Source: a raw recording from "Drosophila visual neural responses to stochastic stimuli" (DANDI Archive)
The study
The authors changed ion channel expression in single cell types of the fly's motion-detection circuit and asked how the timing of excitatory and inhibitory inputs relates to the speed tuning of direction-selective T4 and T5 cells. Mi1 is a medulla neuron that excites T4.

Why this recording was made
It is one of many two-photon recordings of Mi1 in control and manipulated flies during visual stimulation; this clip was not chosen for its content. The living female fly has a dominant-negative Shaker potassium channel in Mi1. Mi1 expresses GCaMP6f, brighter when calcium rises (excitation 930 nm). One fluorescence panel, optic lobe; scale and orientation not recorded. The clip has 195 frames, 0 to 59.69 s, each the average of 4 raw frames (about 0.31 s apart), so faster changes are blurred. It is an excerpt (raw frames 2137-2916 of 11368), timed at a stated 13 Hz (the series header's 3 Hz is taken to be an error). Stimulus content and times are not stored; horizontal stripes or uniform flicker are probably stray stimulus light. Stored frames appear already motion-corrected, so black margins and jumps may occur; contrast is fixed, with 1 px smoothing.

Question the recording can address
Does Mi1 calcium fluorescence change during the clip, and if so where and when?

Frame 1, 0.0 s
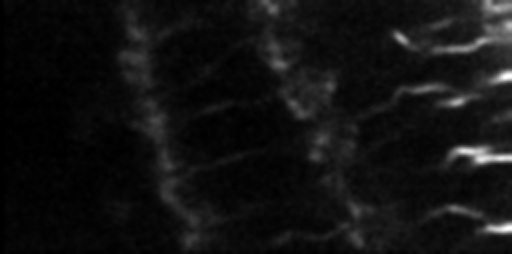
The frame shows Mi1 neurons repeated across the columns of the fly's medulla. Two bands of patchy fluorescence are probably layers where Mi1 terminals and dendrites branch, and the thin neurites between them are the stalks linking one cell's arbors. From other work, each Mi1 serves about one point in visual space and arborizes in layers M1, M5 and M9-10. Its main input, L1, releases glutamate in response to darkening, which inhibits Mi1; brightening relieves that inhibition, so Mi1 depolarizes, calcium enters, and it excites T4 with acetylcholine in M10. The inversion needs the glutamate-gated chloride channel GluClα somewhere in the circuit, but Mi1 keeps its responses when it alone loses that channel, and GABA contributes too [PMC6845231]. Which layers these bands are cannot be settled without an orientation.

Dominant-negative Shaker subunits join normal ones and cripple the tetrameric channel, which should weaken the fast potassium current that helps shape and curtail depolarization. The recording asks whether Mi1 calcium changes, and where; averaging blurs fast kinetics, and without a control the clip cannot isolate the channel's effect.

For now, GCaMP6f is dim in both bands and much brighter in several winding neurites beside them, possibly stalks toward another layer or cell-body fibres. That contrast may reflect resting calcium, indicator amount or focal plane, so one frame cannot show whether any cell is responding.

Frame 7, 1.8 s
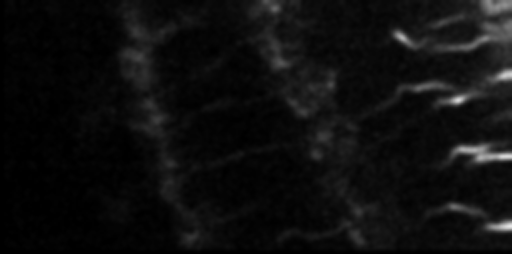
Mi1 arbors hold their starting fluorescence for about 1.5 s, then drop together. Both bands peak slightly at 1.2 s and by 1.8 s have lost about a quarter of their signal, two to three times or more the usual flicker between neighbouring frames. A shared fall in calcium is possible, since GCaMP6f can dim within a few hundred milliseconds. The bright neurites beside the arbors fade in the same frame, however, so a brief shift of the tissue in depth could contribute, and one low frame does not show that the drop will last.

One neurite can be followed faintly from the second band out to a bright segment, most clearly around 0.9–1.2 s, which supports the idea that these fibres belong to the same Mi1 cells as the arbors. Their stronger brightness may reflect indicator content or resting calcium rather than a brief visual response.

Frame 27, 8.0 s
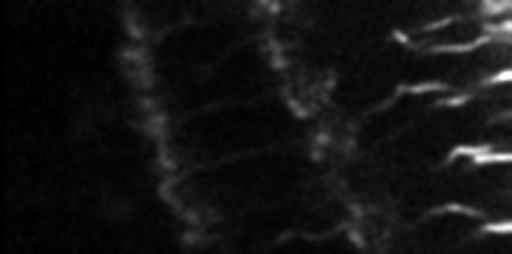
Mi1 calcium probably dips and recovers across many columns together. After a partial rebound near 3 s, both arbor bands fall to a floor by about 4 s, roughly half their starting level, and stay there until about 6.5 s. They begin to recover by 7.1 s and climb most between 7.4 and 8.0 s, ending well above their level at 1.8 s. The change spans the whole length of both bands and is far larger than the flicker between neighbouring frames. A shared cause fits: a widespread change in light could alter L1's glutamate release and so the inhibition of many Mi1 cells at once, though no stimulus record confirms this.

Movement in depth remains a rival. The neurite running out from the second band nearly vanishes at 5.8 s and returns by 8.0 s, while the paired neurites farther along hold more steadily. That unevenness could mean calcium changes most near the arbors, or that thin processes left the focal plane. The bands keep their positions, which argues against sideways movement.

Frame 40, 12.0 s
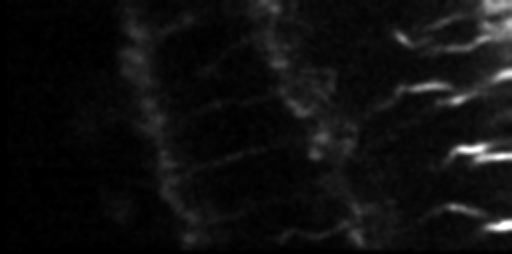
Mi1 arbors stay raised for about four seconds and then begin to lose the signal. Both bands peak at about 8.6–8.9 s and sag unevenly, with dips at 9.8 s and rebounds at 10.5 and 11.7 s, the last nearly restoring the second band. At 12.0 s both drop by about a fifth within a single frame. If this is calcium, entry is sustained while a shared drive lasts and declines as the drive weakens; renewed glutamate inhibition from L1 could do that in many columns at once, which is a guess.

Several outer neurites flicker with the arbors, brightening at 11.7 s and dimming at 12.0 s, while one of the brightest pair strengthens slightly. Brief depth movement therefore probably adds to the flicker. The lower stalk's junction with the first band, clear at 8.0 s, has become faint, as expected from either falling calcium in that part of the cell or a small refocusing. The start of a fall at 12.0 s needs later frames to confirm it.

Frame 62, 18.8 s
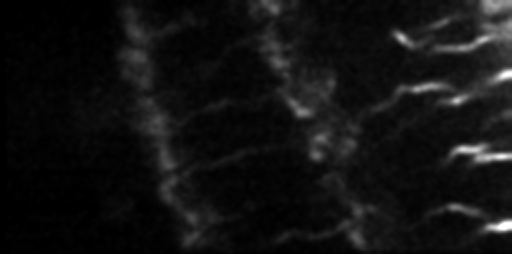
Mi1 arbors go through a second shared low and recovery. Both bands keep falling to about 13.5 s, near half their raised level. They then brighten together at 15.4–16.6 s, the second band most, where the lower edge of its arbor loop becomes especially bright, but the gain fades by 17.8 s. A second, larger rise follows in both bands, nearly complete by 18.8 s. Calcium probably enters across many columns in this rise, as would follow if a widespread light change relieved L1's inhibition. It begins about ten seconds after the previous one at 7.4 s, so a recurring shared drive is possible. The smaller, earlier brightening does not fit that spacing; it could be weaker calcium entry or partly movement.

At 18.8 s the lower stalk's junction with the first band returns and the fibre leaving the second band strengthens, as calcium or refocusing could produce. The paired outer neurites are slightly dimmer than at 12.0 s, so the change is not a general gain in detection, and some depth shift probably accompanies it.

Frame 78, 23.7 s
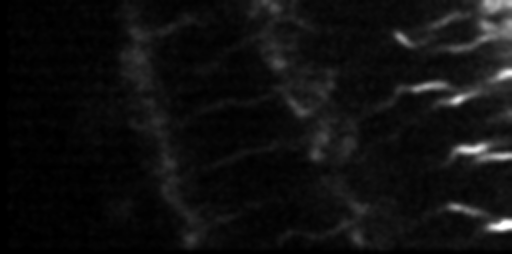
Mi1 arbors hold their recovery for about three and a half seconds, until 22.5 s, before fading across many columns. A small dip at 21.2 s is fully reversed: at 22.2 s both bands are as bright as at 19.4 s. They then lose more than a third of their signal by 23.7 s, along the whole first band and in the lower edge of the second band's arbor loop. Calcium may be falling as inhibition of Mi1 returns, from L1 or from GABA neurons, which remains a guess. Falls starting near 12.0 and now 22.8 s are about as far apart as the two large rises, so a recurring drive becomes more plausible.

The neurites do not fade uniformly. The lower stalk's junction with the first band weakens with the arbors, whereas the uppermost stalk stays easy to follow. The uppermost outer fibre dims as a neighbour of the fibre leaving the second band brightens. A change strongest in arbors fits local calcium, but opposite changes in the outer fibres suggest some depth movement as well.

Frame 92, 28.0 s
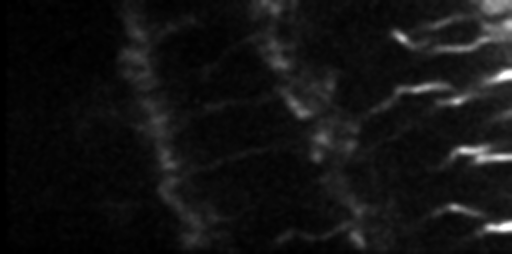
Mi1 arbors brighten together again, with a third large rise. They first fade a little further, to a floor at about 25.5–26.5 s, roughly half the raised level. The climb starts near 27.4 s and is steepest by 28.0 s, along the whole length of both bands. Calcium entering many columns at once would produce this, probably through a shared input. The large rises begin near 7.4, 17.8 and now 27.4 s, about ten seconds apart, which makes a recurring drive likely even though the stimulus is unknown.

The stalks brighten with the arbors: the lower stalk regains its junction with the first band and the fibre leaving the second band strengthens. The uppermost outer fibres brighten as well, but one of the brightest pair dims and the neighbour of the fibre leaving the second band barely changes. Calcium rising in arbors and stalks explains most of this; the unequal outer fibres suggest the tissue also shifts slightly in depth.

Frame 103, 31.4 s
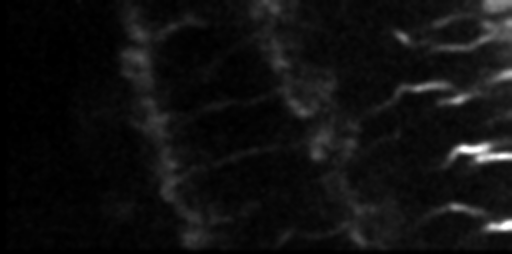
Mi1 arbors rise further just after 28.0 s, peak between 28.3 and 29.8 s, then sag across many columns to 31.4 s, losing roughly a quarter to a third of their signal, slightly more in the second band. They remain well above the floor before the rise. If this is calcium, entry peaks and then settles while the shared drive continues; in other recordings Mi1 answers a 5-second light step with a transient that decays to a plateau [PMC6845231]. The likeness is only suggestive here, because the stimulus is not stored.

The neurites do not follow the arbors. The stalks between the bands stay visible, and the uppermost one, leaving the first band, is brighter at 31.4 s. Among the outer fibres, the uppermost fades while the lower pair brightens, and a short segment appears beside the second band. Such opposite changes fit a depth shift better than a shared calcium signal, so part of the sag may be movement.

The lower stalk keeps its junction with the first band while the arbors dim, so this stalk is neither leaving focus nor losing its calcium yet.

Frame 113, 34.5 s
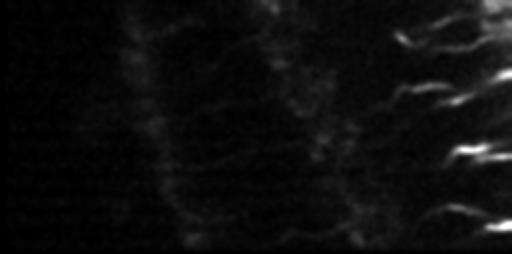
Mi1 arbors lose fluorescence together in the fastest large fall so far. Both bands rebound at 32.0–32.3 s, with the second band's arbor loop sharply outlined again. They then drop by more than a third along their whole length by 32.9 s and remain low, falling a little further by 34.5 s. If this is calcium, entry probably stopped in many columns at once, because a drop within about 0.6 s suits GCaMP6f's decay. Renewed inhibition after L1 releases glutamate could close voltage-gated calcium channels this way, though the stimulus is unknown. The fall comes about five seconds after the rise near 27.4 s and ten after the last fall.

The neurites favour calcium. Stalks between the bands fade but largely keep their courses, while the bright outer fibres dip at 32.9 s and mostly recover. A lasting fall strongest in arbors and stalks fits loss of local calcium. Depth movement still contributes, since the uppermost outer fibre brightens at 33.5–33.8 s as the arbors stay dim.

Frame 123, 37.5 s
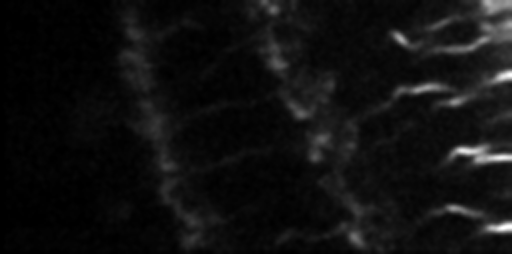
Mi1 arbors brighten together for a fourth time, and abruptly. Both bands stay low through 37.2 s with only small flicker, then gain more than half along their whole length by 37.5 s, sharpening the second band's arbor loop. A rise this quick across many columns suits GCaMP6f reporting synchronous calcium entry, probably through voltage-gated channels as Mi1 cells depolarize. A widespread brightening that cuts L1's glutamate release could do this, though no stimulus record confirms it. With the sharp fall near 32.6 s, the arbors look switched between two levels, about five seconds on each, so a stepped shared input fits well.

The stalks and the fibre leaving the second band strengthen with the arbors, as calcium or refocusing could produce. The brightest outer pair hardly changes as the arbors jump, which argues against a general change in detection or a large loss of focus beforehand. Some outer segments do brighten, so spread of calcium into them or slight movement may accompany the rise.

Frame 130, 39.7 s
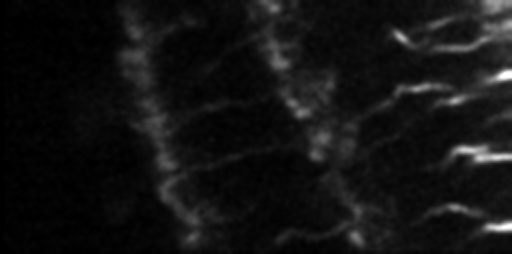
Mi1 arbors keep gaining after the jump at 37.5 s, consistent with sustained calcium entry under a shared drive. Both bands climb further by 37.8–38.2 s, dip at 38.8 s and recover at 39.1 s; at 39.7 s the first band is about half again as bright as at 37.5 s and the second about a quarter brighter. The outer neurites weaken in the 38.8 s frame while the stalks stay traceable, so brief movement is at least as likely as an interruption of calcium entry.

The thin neurites strengthen with the arbors. By 39.7 s the lower stalk runs from a bright junction with the first band nearly to the second, the uppermost stalk is clearer, and the fibre leaving the second band also gains. Calcium could build up in these processes while the cells stay depolarized. The outer fibres mostly hold, so the gain is not general, though a small depth shift bringing stalks into focus may add to it.

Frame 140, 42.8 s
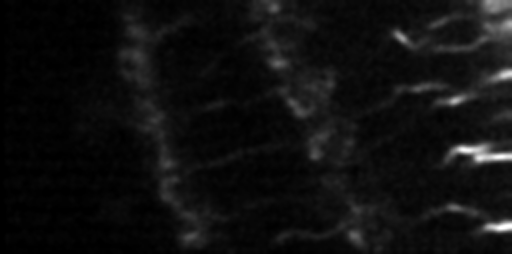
Mi1 arbors fall together again, ending about five seconds of raised fluorescence. Both bands hold with modest flicker to 42.2 s, then dim along their whole length by 42.8 s, and the second band's arbor loop loses contrast. If this is calcium, entry probably stopped in many columns at once, as renewed glutamate inhibition from L1 could cause. The latest steps, a rise near 27–28 s, a fall near 32.6 s, a rise near 37 s and now this fall, are each roughly five seconds apart. That spacing favours an alternating shared input, perhaps light switching between two levels, although no stimulus record confirms it.

The stalks weaken too, the lower one most at its junction with the first band. The fibre leaving the second band had already begun fading by 41.8 s, before the arbors dropped, while the bright outer pair holds or brightens slightly. Some depth drift therefore probably overlaps the fall.

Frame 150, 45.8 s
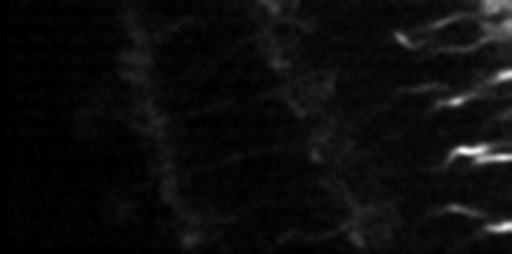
Mi1 arbors complete their fall with a slow tail. About half of the loss from 42.2 s was already present at 42.8 s and more than two thirds by 44.0 s; both bands then creep down along their whole length and are lowest at 45.8 s, when the second band's arbor loop has lost most of its outline. A quick first part followed by a tail of about three seconds resembles the earlier falls and still fits a two-level input. GCaMP6f alone should clear in well under a second, so if the tail is calcium, entry may be withdrawn gradually as inhibition builds, or Mi1 may export and buffer the last calcium slowly.

The stalks fade after the arbors begin to: the lower one stays clear to about 43.7 s, then weakens. The fibre leaving the second band nearly disappears, while the brightest outer pair holds. That gradient suits calcium falling mainly near the synapses. However, the segment beside that fibre brightens around 44.3–45.2 s as the fibre itself fades, so slow depth drift probably contributes.

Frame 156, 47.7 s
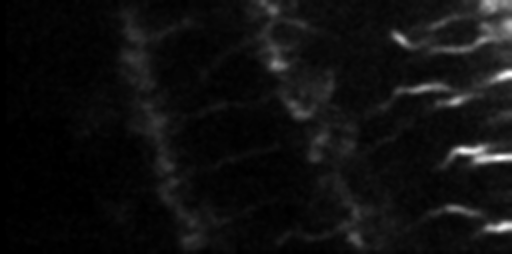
Mi1 arbors brighten together for a fifth time, again abruptly. Both bands stay low with flicker through 47.1 s, the second band gains slightly at 47.4 s, and by 47.7 s both are brighter along their length, with the second band's arbor loop outlined again. Synchronous calcium entry across many columns could do this, probably as a shared input depolarizes Mi1. Large rises near 7.5, 18, 27.5, 37.5 and now 47.7 s are about ten seconds apart, so a recurring, perhaps light-driven, input is likely.

The stalks sharpen too, and fibres leaving the second band become traceable outward. One fibre's outer segment more than doubles in brightness while its neighbour stays level, and the brightest outer pair changes little. Calcium confined largely to arbors and nearby processes fits most of this. The unequal behaviour of two adjoining outer segments suggests a small depth shift as well, so some movement could share the timing.

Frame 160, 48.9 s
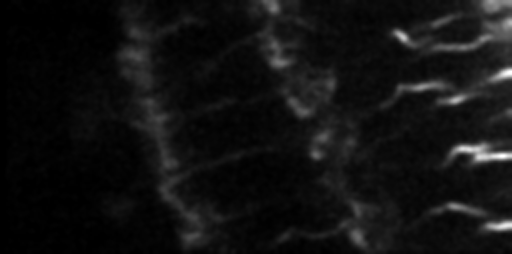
Mi1 arbors pause and then climb again after the rise at 47.7 s, as expected if calcium entry continues to build while the shared drive lasts. Both bands hold nearly level at 48.0–48.3 s and gain at 48.6–48.9 s, the first band by about a third and the second by less. The second band's arbor loop brightens along its outer edge while its lower edge fades slightly by 48.9 s. This extends the same rise rather than starting a new response.

The stalks gain too. The lower stalk becomes continuous with the first band by 48.9 s, forming a clear junction where one Mi1 cell probably enters its arbor, while the stalk above loses its end near the second band. Among the fibres leaving the second band, one dips at 48.3 s and regains its inward bend, as its lower neighbour nearly disappears. Calcium rising in the first band would strengthen its junction with the stalk, but losses beside gains mean a small depth shift probably contributes, so part of the first band's gain may be refocusing.

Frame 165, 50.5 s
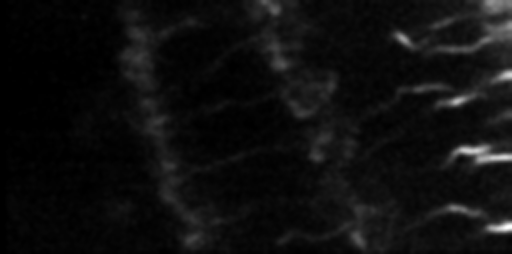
Mi1 arbors reach their peak for this cycle at about 49.2 s and then lose part of the gain across many columns. Both bands are dimmer by 49.8 s and lowest at 50.5 s, when the second band's arbor loop has lost its bright lower edge. They remain well above the floor before the rise at 47.7 s, so this is a partial decline within the raised phase. If it is calcium, entry may be settling from a peak toward a lower sustained level; adaptation of the shared input or growing inhibition could do that, and the movie does not separate them.

The neurites point to movement as well. The lower stalk's junction weakens with the arbors, while the stalks' middle lengths stay easy to trace. One fibre leaving the second band loses nearly half its outer brightness as its neighbour holds or brightens slightly. Calcium falling everywhere would not produce that, so a depth shift probably contributes to the arbor loss.

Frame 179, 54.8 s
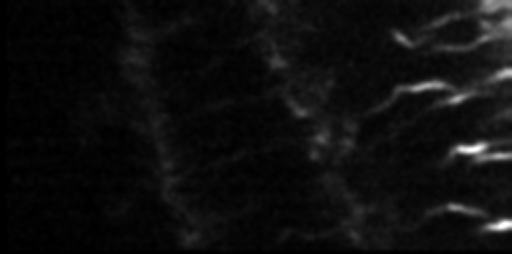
Mi1 arbors hold a reduced but still raised level for about two seconds, then fall together to a floor. Both bands rebound slightly at 51.1 s and vary little to 52.6 s, then dim along their whole length by 53.2 s and reach a low at 54.2 s. The stalks fade with them, and the lower one again loses its junction with the first band. If this is calcium, entry is withdrawn in many columns at once, perhaps as inhibition of Mi1 returns. The fall begins about five seconds after the last rise and ten after the fall near 42.5 s, and like that one it has a quick part and a slower tail.

At 54.8 s the second band partly regains its arbor loop and the patches beside it, while the first band stays dim. One fibre leaving the second band brightens strongly, as it did briefly at 52.6 s, yet its neighbour does not. Local calcium in one cell is possible, but a depth shift bringing this fibre and adjacent arbor into focus is likelier, so this is not yet a shared recovery.

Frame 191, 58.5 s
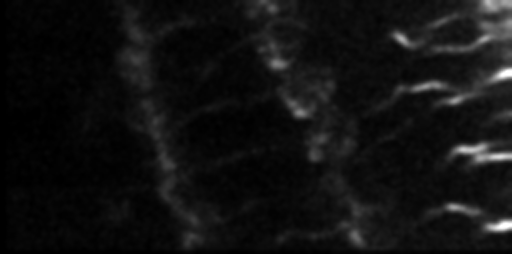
Mi1 arbors brighten together for a sixth time, across many columns. The first band stays at its floor from about 55.1 s to 57.2 s, and the partial gain in the second band at 54.8 s gives no lasting rise. Both then rise along their whole length from 57.5 s, about doubling by 57.8 s in the first band, and are still slightly higher at 58.5 s. Synchronous calcium entry fits, and the dark gaps between neurites do not brighten too, so stray light is an unlikely cause.

The rise comes ten seconds after the last, as did each large rise before it, making a recurring input more convincing. Periodic relief of Mi1 from inhibition set by L1 is probable, but the stimulus is unknown.

The stalks strengthen unequally: the uppermost pair becomes clear, while the lower stalk's middle changes little even as the first band beside it gains. The fibre leaving the second band partly recovers from its fading, and one of the brightest outer pair stays level as its partner brightens. Some depth movement therefore still accompanies the cycle, and could recur with the stimulus.

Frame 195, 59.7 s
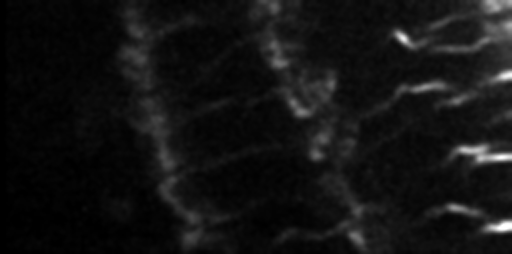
Mi1 arbors keep gaining fluorescence across many columns to the end of the clip, consistent with sustained calcium entry under a shared drive. Both bands dip slightly at 58.8 s, then climb at 59.1–59.4 s and end at their highest since the rise near 57.5 s, the first band having gained about a fifth since 58.5 s. The outer neurites dim at 58.8 s too, so a brief movement is at least as likely as an interruption of entry.

The lower stalk's junction with the first band becomes distinct again and by 59.7 s the stalk runs nearly to the second band. The junction brightens as the arbor does, so it needs no separate cause beyond rising calcium. The fibre leaving the second band regains its inward course as its neighbour dims, however, so a small depth shift probably contributes.

Overall, Mi1 fluorescence does change, mainly in both arbor bands, with large rises about ten seconds apart through the whole clip. Periodic calcium entry is the likelier main cause, but movement is not fully excluded, and Shaker's effect cannot be judged without controls.

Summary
Mi1 neurons relay brightening signals to T4. From other work, darkening makes L1 release glutamate, which inhibits Mi1; brightening lifts that inhibition, so Mi1 depolarizes and calcium enters. GluClα in the circuit and GABA inhibition both matter for this response [PMC6845231]. Here two arbor bands, linked by thin stalks, changed fluorescence together across many columns, in a cycle of about ten seconds through the whole clip. They started high, fell after 1.5 s to a floor at 4–6.5 s, and rose near 7.5, 18, 27.5, 37.5, 47.5 and 57.5 s, each time holding raised for roughly five seconds. Falls came near 12, 23, 32.6, 42.6 and 52.7 s, usually a quick step followed by a tail of a few seconds. A smaller brightening at 15.4–16.6 s and a sag after 49.2 s were extra. The brighter outer neurites (probably cell-body fibres or stalks) changed much less overall, and some in opposite directions. A recurring shared input, perhaps alternating light, probably drives calcium entry by relieving inhibition; small depth movements add to it.

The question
Largely answered. Mi1 fluorescence does change, in both arbor bands along their whole length: raised phases are about twice the floor in the first band and 1.7–1.9 times in the second, while the outer neurites as a group differ by only about 10%. The clearest transitions are the fall at 32.3–32.9 s and the rises at 37.2–37.8, 47.1–47.7 and 57.2–57.8 s. The arbors keep their positions and their fine pattern between high and low phases, so calcium is the likelier main cause. Movement is not fully excluded, because neighbouring outer neurites sometimes brighten and dim in opposite directions. Without stimulus times the changes cannot be called visual responses, and without matched controls they say nothing about Shaker.

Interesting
1. The arbors alternate between about five seconds high and five low. In other work, Mi1 follows 5-second light and dark flashes with a rise and plateau in light and a return to baseline at light-off [PMC13211874, PMC6845231]. Clips from a second fly with the same Shaker manipulation and from two with para RNAi also cycle at about ten seconds, whereas one control clip and a third Shaker fly show no clear cycle. I am fairly sure of the recurrence, and think a flash stimulus probable. Aligning the full recording to stimulus times would test it.

2. The outer neurites stay bright while the arbors swing. Calcium entry may be concentrated near synapses, with the outer fibres holding more indicator or resting calcium. I am fairly sure of the contrast, unsure of its cause; in the second Shaker fly an outer fibre does follow the arbors. Co-expressing a calcium-insensitive red marker and taking the ratio would separate these.

3. The uppermost stalk and the middle of the lower stalk tend to build up later in each raised phase than the arbors, by roughly half a second on average, although the lower stalk's junction with the first band rises with the arbor. Calcium could spread or accumulate along the stalks, but a recurring small depth shift is possible. Confidence is low. Fast volumetric imaging of single labelled Mi1 cells, with the same red marker, would decide.

